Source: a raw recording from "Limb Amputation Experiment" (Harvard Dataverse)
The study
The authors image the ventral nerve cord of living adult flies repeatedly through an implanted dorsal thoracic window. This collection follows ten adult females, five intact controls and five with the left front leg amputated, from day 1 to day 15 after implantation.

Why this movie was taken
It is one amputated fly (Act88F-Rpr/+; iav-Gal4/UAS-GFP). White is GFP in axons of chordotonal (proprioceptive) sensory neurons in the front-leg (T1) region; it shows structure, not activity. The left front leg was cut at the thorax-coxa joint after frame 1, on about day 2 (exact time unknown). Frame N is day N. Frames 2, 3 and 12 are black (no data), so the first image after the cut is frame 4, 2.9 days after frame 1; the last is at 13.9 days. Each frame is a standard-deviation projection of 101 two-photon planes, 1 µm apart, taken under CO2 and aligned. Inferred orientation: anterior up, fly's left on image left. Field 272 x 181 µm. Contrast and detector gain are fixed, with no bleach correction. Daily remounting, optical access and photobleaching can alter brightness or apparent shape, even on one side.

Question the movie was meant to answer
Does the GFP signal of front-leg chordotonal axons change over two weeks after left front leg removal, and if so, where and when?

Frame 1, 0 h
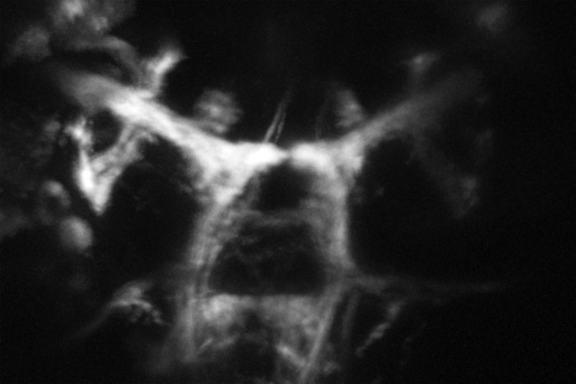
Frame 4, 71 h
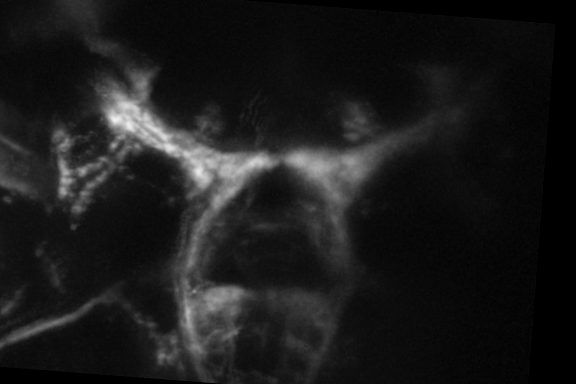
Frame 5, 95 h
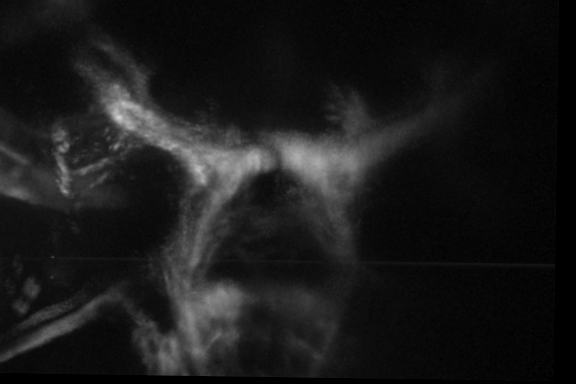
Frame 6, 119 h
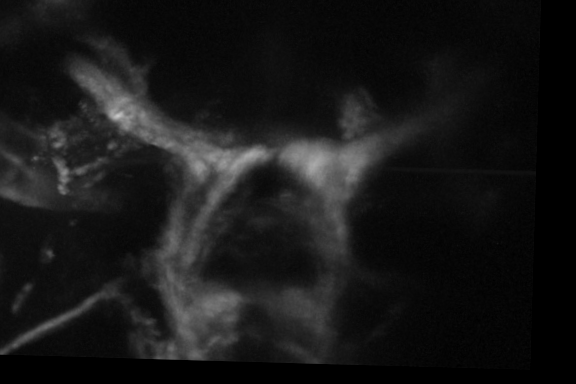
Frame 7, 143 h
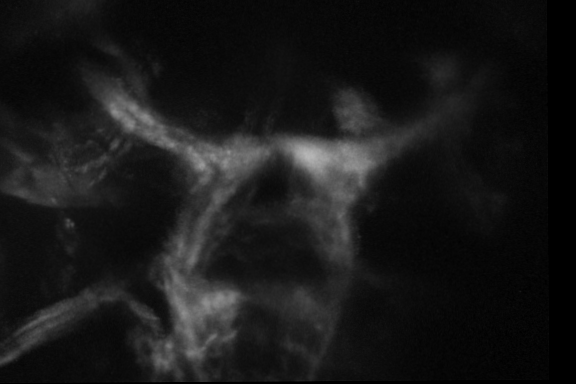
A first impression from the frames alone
A discrete part of the cut projection is lost early and completely while the main bundle and arbor persist. Seen: the left cluster is brighter than the right before the cut, weaker than it at 71 h, reduced to specks at 95 h, and essentially absent by 143 h. It never returns, even on days when the right cluster and nearby thin fibres are plain. The left bundle stays unbroken into T1 throughout. Inference: either labelled subtypes differ in how fast they degenerate, or the cluster contains only cut axons while the bundle and arbor contain uncut ones too. The projection collapses 101 planes, so the cluster may not be a terminal field at all. It could lie at another depth or outside the neuropil and have been damaged mechanically by the amputation.

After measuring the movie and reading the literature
One nerve-ending patch nearly vanishes after leg loss
In all four amputated flies examined, but in neither of two intact flies, one small round patch of labelled sensory nerve endings on the cut side of the nerve cord lost over 90% of its brightness by about a week after the first image, while the neighbouring main branch kept roughly half its brightness relative to the other side; why the two differ was not tested.

What was not tested comes first. The depth of the patch, its connection to the leg nerve and its neuron type were not available, so the cause is inference.

What is seen is solid. In front of each front-leg neuropil sits a small round patch of GFP-labelled fibres. In LR_fly5 the left patch is the brighter one before the leg is cut, is dimmer at 71 h, is specks at 95 h and is nearly gone by 143 h. The same near-loss occurs in 4 of 4 amputated flies and 0 of 2 intact ones. Under a generous search for any remnant, the left patch ends at 2-7% of its own starting brightness in amputated flies against 58-71% in controls.

Three points narrow the first reader's wording. The loss is not proved complete: LR_fly3 keeps a faint remnant. The main arbor does not simply persist: relative to the right it falls to 41-60% in all four amputated flies and not in the two controls. And the patch is not alone, since a lateral knob and a lateral V on the left also fade by eye. One control speaks partly against a clean contrast: in Control_fly4 the patch ratio fell to about half while the arbor did not, though the patch stayed plain.

Could the imaging have made this? A standard-deviation projection can exaggerate losses near zero, but correcting for that leaves at most 18%. Remounting would not pick the cut side in every fly. Projection could, however, hide loss inside the thick arbor. Tearing by the cut is unlikely in the three flies with a stack taken just afterwards, where the patch is still present; LR_fly5 has no such frame.

The simplest account, about 65% likely, is composition: the patch is nearly all cut leg axons, which die and are cleared on an ordinary timescale, while the arbor also holds uncut labelled axons. Midline fibres clearly survive on both sides in only two of the four cut flies; in LR_fly4 the left one is weak late. Lingering debris could also explain the plateau. A faster-dying subtype is hinted at by timing in two flies and not supported in two.

The source paper already reports terminal loss in these flies, calls it uneven across regions and offers both explanations. What may be new is only the naming and measurement of this patch, and its figures, which I could not see, may show that too.

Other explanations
1. Labelled subtypes degenerate at different speeds (about 15%; could coexist). For, 2 of 4: rescaled to each structure's own plateau, the cluster leads in LR5 (frame 5: 0.89 of its loss against 0.36) and LR1 (frame 3: 0.71 against 0.31). Against, 2 of 4: LR4 shows little lag (frame 4: 0.77 against 0.69; frame 5: 0.92 against 0.93), and LR3 goes the other way (arbor ratio already 0.36-0.46 at frames 3-4). Subtype was not labelled.
2. Residual debris, slower glial clearance, or overlapping light keeps the arbor bright, with no uncut axons needed (about 12%). For: left bundle and arbor look granular. Against: stable for over a week. Not tested.
3. Local mechanical damage (about 4%). For LR5: untestable, frames 2-3 are black. Against in 3 of 3 flies with a day 2 stack: the cluster is still present immediately after the cut and fades over days.
4. Depth, remount or projection artefact (about 3%). The z-stacks could not be inspected. Against: same side in 4/4, permanent, right cluster and nearby left structures visible. 
5. Bleaching or side bias (about 1%). Controls bleach without losing the patch, although C4's ratio halves.

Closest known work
Nearest: PMC9411199 (opened), same flies, same phenomenon, same two explanations. Left as new: only naming this cluster and measuring its near-loss against the arbor's halving, and even that may be in figures I could not see.
PMC5565368 (opened, passages): foreleg cut, Gr22c gustatory axons gone at 48 h; Wld-s blocks fragmentation, draper needed for clearance; different neurons, no terminal-field comparison.
PMC12048489 (opened, passages): front-leg femoral chordotonal subtypes have distinct arbors, some club axons ascend; no injury; cluster not matched to a subtype.
PMC8665017 (opened, passages): iav-Gal4 labels these axons in T1; subtypes target distinct VNC regions; no injury.
PMC12975126 (opened, passages): iav-Gal4 labels the wing radius chordotonal organ, so labelled non-leg axons exist; no injury.
PMC10442544 (not opened; search): review of fly axon degeneration.

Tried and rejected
Bundle left/right ratio: fixed ROIs miss the moving bundle, values 0.3-42. Fixed-ROI cluster ratio in LR3 frame 4 (1.89 of baseline) judged mis-centred; tracking gives 0.69-0.71. Right-tracked ROI in LR5 hit the 10-pixel limit and may miss the left site; replaced by an independent search on each side. Medial-neighbour contrast on the right of C1 gave negative values because midline fibres fall in the reference disc, so not used. Timing comparison kept only as weak evidence since flies disagree. Searches for subtype timing after leg axotomy found nothing nearer than the source paper.
Projection: each frame is a standard-deviation projection, in which weak signal adds to noise in quadrature, so plain subtraction can exaggerate a near-zero loss. Redoing it in quadrature raised the residual in LR4, LR3 and LR1 (to 0.06-0.18) but left the loss intact. Projection can also hide arbor loss by stacking planes; this cannot be excluded.

